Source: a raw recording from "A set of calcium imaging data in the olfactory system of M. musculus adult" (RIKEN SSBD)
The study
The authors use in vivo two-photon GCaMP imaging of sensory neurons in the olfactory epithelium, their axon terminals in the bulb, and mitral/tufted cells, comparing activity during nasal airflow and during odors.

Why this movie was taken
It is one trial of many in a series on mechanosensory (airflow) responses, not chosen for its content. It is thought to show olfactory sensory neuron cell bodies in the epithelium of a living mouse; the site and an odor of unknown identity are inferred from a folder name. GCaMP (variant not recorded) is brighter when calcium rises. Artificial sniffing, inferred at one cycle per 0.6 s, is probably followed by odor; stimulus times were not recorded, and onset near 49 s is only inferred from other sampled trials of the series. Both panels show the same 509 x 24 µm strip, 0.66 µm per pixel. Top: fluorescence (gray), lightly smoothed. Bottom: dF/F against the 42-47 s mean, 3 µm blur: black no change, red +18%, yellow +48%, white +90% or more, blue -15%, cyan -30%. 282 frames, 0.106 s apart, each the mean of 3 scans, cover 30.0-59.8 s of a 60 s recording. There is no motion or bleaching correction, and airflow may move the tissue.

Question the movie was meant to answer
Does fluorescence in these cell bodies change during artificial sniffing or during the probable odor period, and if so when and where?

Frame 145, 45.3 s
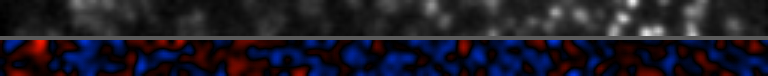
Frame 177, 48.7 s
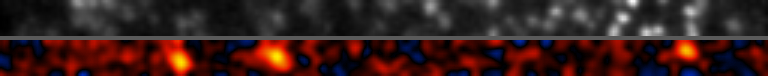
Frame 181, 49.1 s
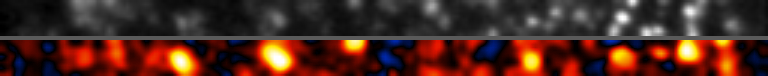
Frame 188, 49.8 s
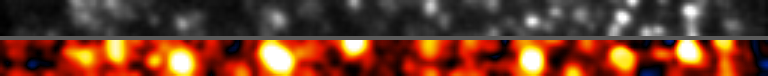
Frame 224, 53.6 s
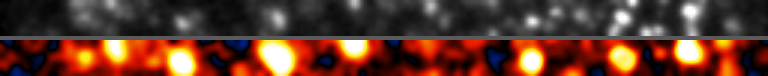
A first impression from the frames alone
Neurons join in a fixed order, with delays of a fraction of a sniff to about one sniff. Seen: three somata rise at 48.5-48.7 s, others are clearly up by 49.1 s, and the dim-patch spots strengthen at 49.5-49.8 s. The leaders lie more than 300 µm apart with non-responders and late responders between them, so no front sweeps along the strip. The notes report the same leaders and followers in two other trials. Inference: latency belongs to the cell (receptor sensitivity, cilia, local mucus). Some cells may cross threshold within the first odor sniff and others only on the second, which would give a latency code already in the epithelium.

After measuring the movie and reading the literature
Three smell neurons start before their neighbours
In one patch of a living mouse's nose, three of fourteen responding smell neurons began about a quarter to half a second before the others in all four repeats, a spread shorter than one artificial sniff; published work already reports that such neurons differ in timing and repeat it from trial to trial.

The key tests of cause cannot be run: there is no blank or other odor, no odor arrival time, no shifted sniff phase and no concentration series. The evidence is one site, 14 responding cells and four trials.

Olfactory sensory neurons in this strip do not switch on together. During artificial sniffing the image brightens and dims every 0.599 s. Just after 48.2 s three cell bodies begin to rise, at 48.25, 48.27 and 48.31 s; the other eleven follow at 48.55-48.74 s. The same three lead in 4 of 4 trials, and 43 of 44 follower-trials start after that trial's last leader. Agreement among the ten better-measured cells is strong (W 0.86) and survives changes in outline, background and sniff correction.

Strong cells might only become visible sooner. Each cell was therefore given the leaders' time course at its own amplitude and noise. 37 of 44 follower-trials were later than this allows; 9 of 11 followers passed in at least three trials and 6 in all four. Two weak cells, C154 and N573, passed in only two. Averaging three scans per frame cannot make delays of 2.5-4.6 frames between cells, but it blurs the order inside the follower group.

Several parts of the original account fail. The spread is about 0.8 of a sniff. The dim-patch spots are slow risers, not late starters. What is solid is leaders and then a group, rather than a full ranking. Second-sniff recruitment is not supported but not fully excluded: a planted one-sniff delay is ruled out in all trials for 4 of 11 followers and in none for four weak ones. Sniff phase is the same in every trial.

Onset does not depend on position along the strip, so a simple odor front is not supported. Half-rise time does (rho -0.89; -0.78 to -0.89 by trial) and is unrelated to onset. This counts against a purely cell-intrinsic account and leaves local mucus, depth or delivery open. Two cells clip; the gradient survives without them.

The best explanation is cell-specific sensitivity and transduction kinetics. It is inferred: the link between strength and early onset is weak, is not significant in the better-measured cells, and H532 is strong but late.

The nearest paper opened, PMC7335155, already reports diverse kinetics in soma imaging and waveforms stable across trials when respiration is stabilized. PMC9354957 reports latency varying from cell to cell. PMC6597857 shows varied glomerular onset, and PMC5684307 proposes ordered recruitment by affinity. The probable source paper could not be read. What is left is a four-trial timing of a known property at one site.

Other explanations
1. Local delivery or micro-anatomy (mucus, depth, boundary layer): about 18% as main cause. It would also be stable over trials of one site. A simple front along the strip is not supported for onset. For: half-rise time falls along the strip in every trial (rho -0.78 to -0.89) and still does when resting brightness is held constant (partial rho -0.87).

2. First-sniff versus second-sniff recruitment (the reader's latency-code idea): about 15%. Planting the D183/E275 waveform 0.599 s late gave median onsets of 48.85-48.90 s. Only 4 of 11 followers (B114, F354, H532, I622) are earlier than that range in 4/4 trials. A84 and L723 are in 2/4 and C154 in 1/4. G430, J661, M729 and N573 are in 0/4, so it is not excluded for them (with K691 as template it is 5 of 11 in 4/4). All follower medians are nevertheless earlier than the planted medians. Sniff phase is the same in all trials (0.52-0.53 s mod 0.599), so sniff and odor time cannot be separated.

3. Indicator level, buffering or display clipping: about 4%. K691 and I622 clip during the rise, biasing their peak and t50. Their early rise is unclipped.

4. Sniff-locked motion: about 2%. Modulation is about 1-19% peak-to-peak by cell, but onsets barely change without correction, except weak G430 (48.71 to 48.90 s).

5. Noise or amplitude thresholding: about 1% for the whole effect. It remains possible for C154 and N573 (2/4 trials each).

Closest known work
Nearest: PMC7335155 (passages opened). Mouse OSN somata in vivo by two-photon imaging. Calcium kinetics across OSNs in a field are highly diverse, and each cell's waveform is remarkably stable across trials of the same odor when respiration is stabilized (its Supplementary Fig. 1, not seen). Same: cell type, approach, stable cell-specific timing. Left as new here: only onset times in the first half second for 14 cells at one site.

PMC9354957 (opened): 410 OSN somata; waveform and response latency vary from cell to cell, with a heat map sorted by latency to peak. Differs: time to peak over a 60 s odor, and no trial-by-trial onset order in the text read.

PMC6597857 (passages opened): OSN axon terminals under artificial inhalation, glomerular onset latencies 197-321 ms. Differs: glomeruli, not somata.

PMC5684307 (passages opened): proposes recruitment of receptors in order of affinity within a sniff (primacy code). Same idea as the inference here.

PMC6397951 (abstract only): glomerulus-specific onset latencies in juxtaglomerular cells.

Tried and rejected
- Color-panel timing: rejected, because it is blurred and makes slow risers look late.
- 4-SD threshold crossing alone: depends on SNR in weak cells.
- Earlier wording that all followers lie outside the common-onset range: withdrawn, 37 of 44 follower-trials do.
- Earlier rejection of second-sniff recruitment: narrowed. A planted one-sniff delay is excluded in all trials for only 4 of 11 followers.
- Travelling front: no onset-position relation.
- Later sniff-locked slope peaks in two phase groups: not used, because clipping and over-correction can flip the phase.
- Processing as the source: each frame averages 3 scans (0.106 s) of lightly smoothed 8-bit video. The same averaging applies to all cells and cannot by itself delay one cell by 0.27-0.49 s (2.5-4.6 frames) relative to another. It can blur the 0.2 s order within followers. Neither the 30-59.8 s excerpt nor the dF/F baseline affects the gray-panel onsets.

